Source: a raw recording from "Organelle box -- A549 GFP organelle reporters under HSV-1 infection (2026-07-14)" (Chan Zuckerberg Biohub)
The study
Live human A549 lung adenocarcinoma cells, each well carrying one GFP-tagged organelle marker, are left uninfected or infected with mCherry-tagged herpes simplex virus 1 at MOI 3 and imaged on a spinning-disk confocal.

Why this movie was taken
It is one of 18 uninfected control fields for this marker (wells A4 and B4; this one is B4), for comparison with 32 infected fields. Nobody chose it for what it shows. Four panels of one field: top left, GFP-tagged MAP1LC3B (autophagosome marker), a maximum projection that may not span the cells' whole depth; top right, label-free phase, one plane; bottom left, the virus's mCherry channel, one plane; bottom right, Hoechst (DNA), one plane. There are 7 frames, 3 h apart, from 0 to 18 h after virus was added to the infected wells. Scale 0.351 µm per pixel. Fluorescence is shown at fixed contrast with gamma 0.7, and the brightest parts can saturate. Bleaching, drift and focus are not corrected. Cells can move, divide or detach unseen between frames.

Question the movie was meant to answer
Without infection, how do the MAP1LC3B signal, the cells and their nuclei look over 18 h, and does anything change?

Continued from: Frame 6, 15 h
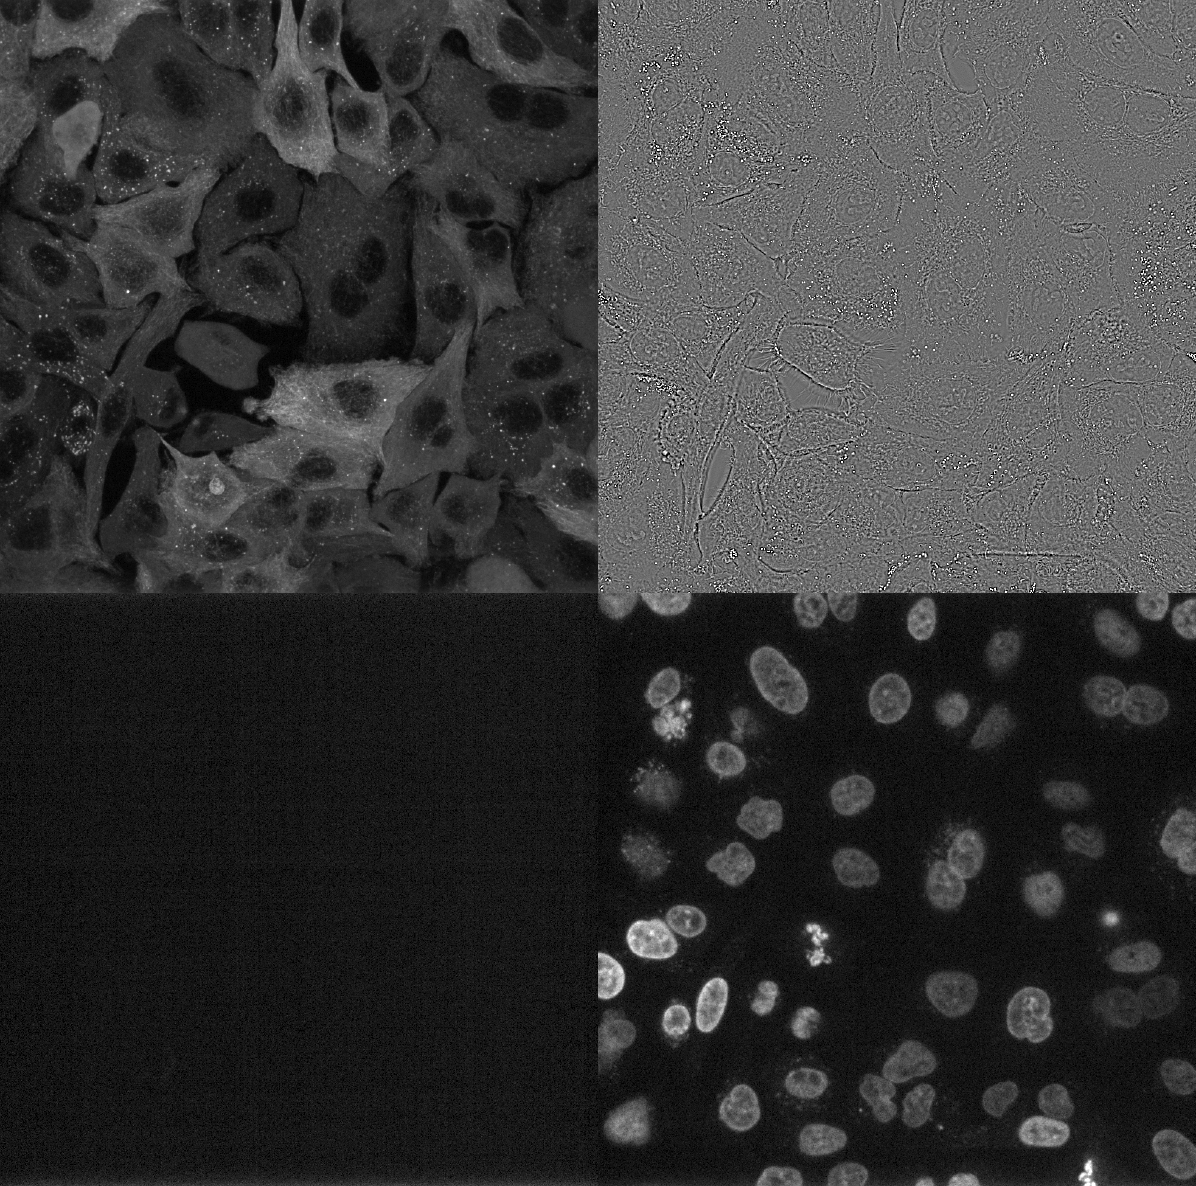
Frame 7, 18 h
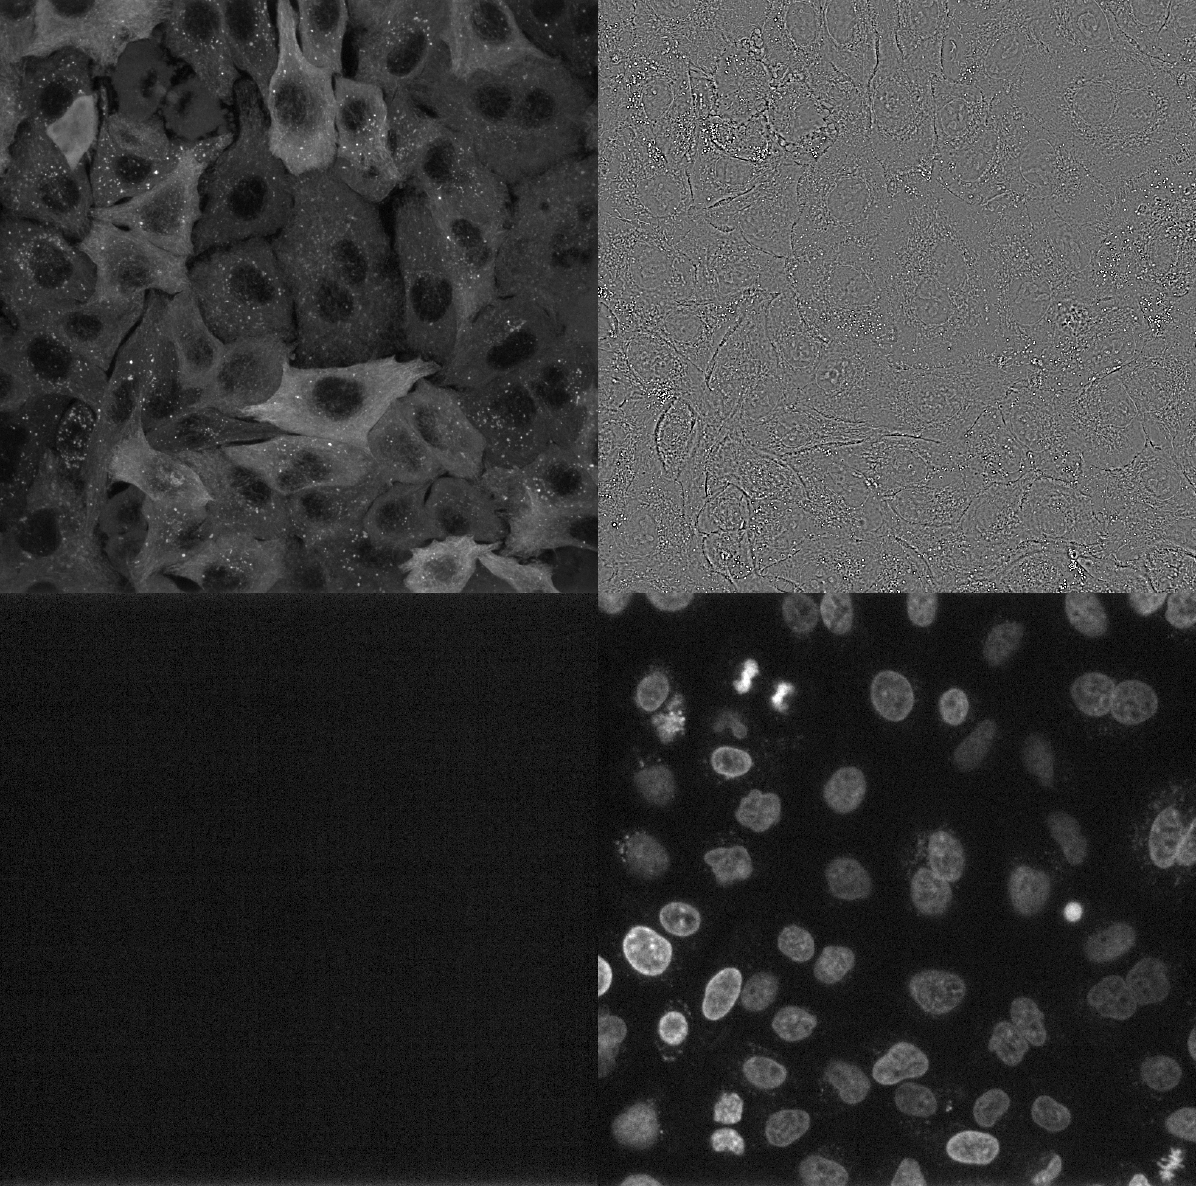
Division continues to drive the changes, and this time a cell is separating its chromosomes. The large upper-left cell, in interphase at 15 h, now holds two compact, parallel chromosome masses about 15 µm apart within two rounded halves, placing it in late anaphase or telophase, probably during cytokinesis. LC3 is dim over both masses. The scattered-chromosome cell beside the gap has become two interphase daughters, which have spread with their neighbours and closed the gap. At the lower left, one nucleus has become two small, dense, lobed ones, as expected just after mitosis, and another cell has condensed its chromosomes at the lower right corner.

LC3 puncta are slightly more numerous again, including in non-dividing cells such as the binucleate one, so autophagosome load fluctuates without infection. The LC3 body has become a loose, irregular patch still lying at the Hoechst-dark spot in its nucleus, suggesting partial loss or remodelling. The granular upper-left nucleus remains undivided, and LC3 still covers it. The small, dense DNA body at the right, beside phase granules, is probably a dead cell's remains. The joined upper-right cells still share one cytoplasm, with their nuclei in contact. Overall, control cells proliferate and crowd together until they cover about 97% of the field, with isolated death or failed mitosis and empty mCherry.

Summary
A549 cells carry tagged MAP1LC3B as a diffuse pool and as puncta, probably mostly autophagosomes, whose number reflects formation against lysosomal clearance. At 0 h the cells formed loose patches covering about 63% of the field. Over the first 3 to 6 h they spread, and puncta per cell area fell by roughly a third, from about 57 to 34 per 1000 µm². After that puncta fluctuated between about 31 and 40, with individual cells such as the binucleate one rising at 9 h.

Division became the main change. One cell had divided by 6 h, condensed chromosomes appeared at 9, 12 and 15 h, and one cell was separating its chromosomes at 18 h. Most mitoses I could follow finished within 3 h. When the nuclear envelope broke down, LC3 filled the former nuclear area. Nuclei rose from about 46 to 74, partly perhaps through migration, and cell cover reached about 97%.

Two cells with ragged chromatin were present from 0 h and met different fates. The mid-left one re-formed a lobed, LC3-excluding nucleus by 12 h without dividing. The upper-left one never did.

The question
Without infection, the cells spread, divide and crowd into a nearly continuous layer. Nuclei remain mostly smooth and in interphase, with scattered mitoses and a few abnormal or dying ones, and mCherry stays empty. These points are clear from 0, 9, 15 and 18 h. LC3 puncta do change: density falls early, then stays on a fluctuating plateau. Three other control fields, in both wells, also fall over the first hours and then level off, so an infected field should be compared with controls at the same hour, not with its own 0 h. The movie therefore answers the question partly. Cell flattening, focus and 3 h gaps blur puncta number, puncta do not measure flux, Hoechst dims by about a third, and these fields cannot show what infection changes.

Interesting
1. The upper-left ragged nucleus had a bar-like form at 6 h, chromosome-like projections at 9 h and granules to 18 h, and LC3 was not excluded from its DNA in any frame. This could be an arrest of 18 h or more, ending in death, while the mid-left cell probably slipped out of mitosis. Slippage and death are known competing fates in drug-arrested cells (PMC3006339). Confidence is moderate; death alone is possible for the first. Histone H2B and tubulin imaging every few minutes, with and without Hoechst and light, would test it.

2. Two upper-right cells, with a cell-free gap between them at 3 h, shared one cytoplasm from 6 h, and their nuclei came from about 26 µm apart to touching by 9 h and stayed so. This is probably spontaneous fusion, and matters as a baseline for virus-induced syncytia. Confidence is moderate, since a hidden bridge between sisters or overlap remains possible. Mixed cytoplasmic labels and a membrane marker would distinguish these.

3. The LC3 ring, about 5 µm wide, lay over a round Hoechst-dark hole in one nucleus at every time point, alternately hollow and filled, before becoming a patch at 18 h. It may be a nuclear inclusion made from an envelope pocket holding cytoplasm; such inclusions in thyroid carcinoma can stain for LC3B (PMC6913918). Confidence is moderate that it is within the nuclear outline and low for its nature, because the LC3 view is a projection. Lamin A/C and p62 labelling with z-stacks and electron microscopy would test this.

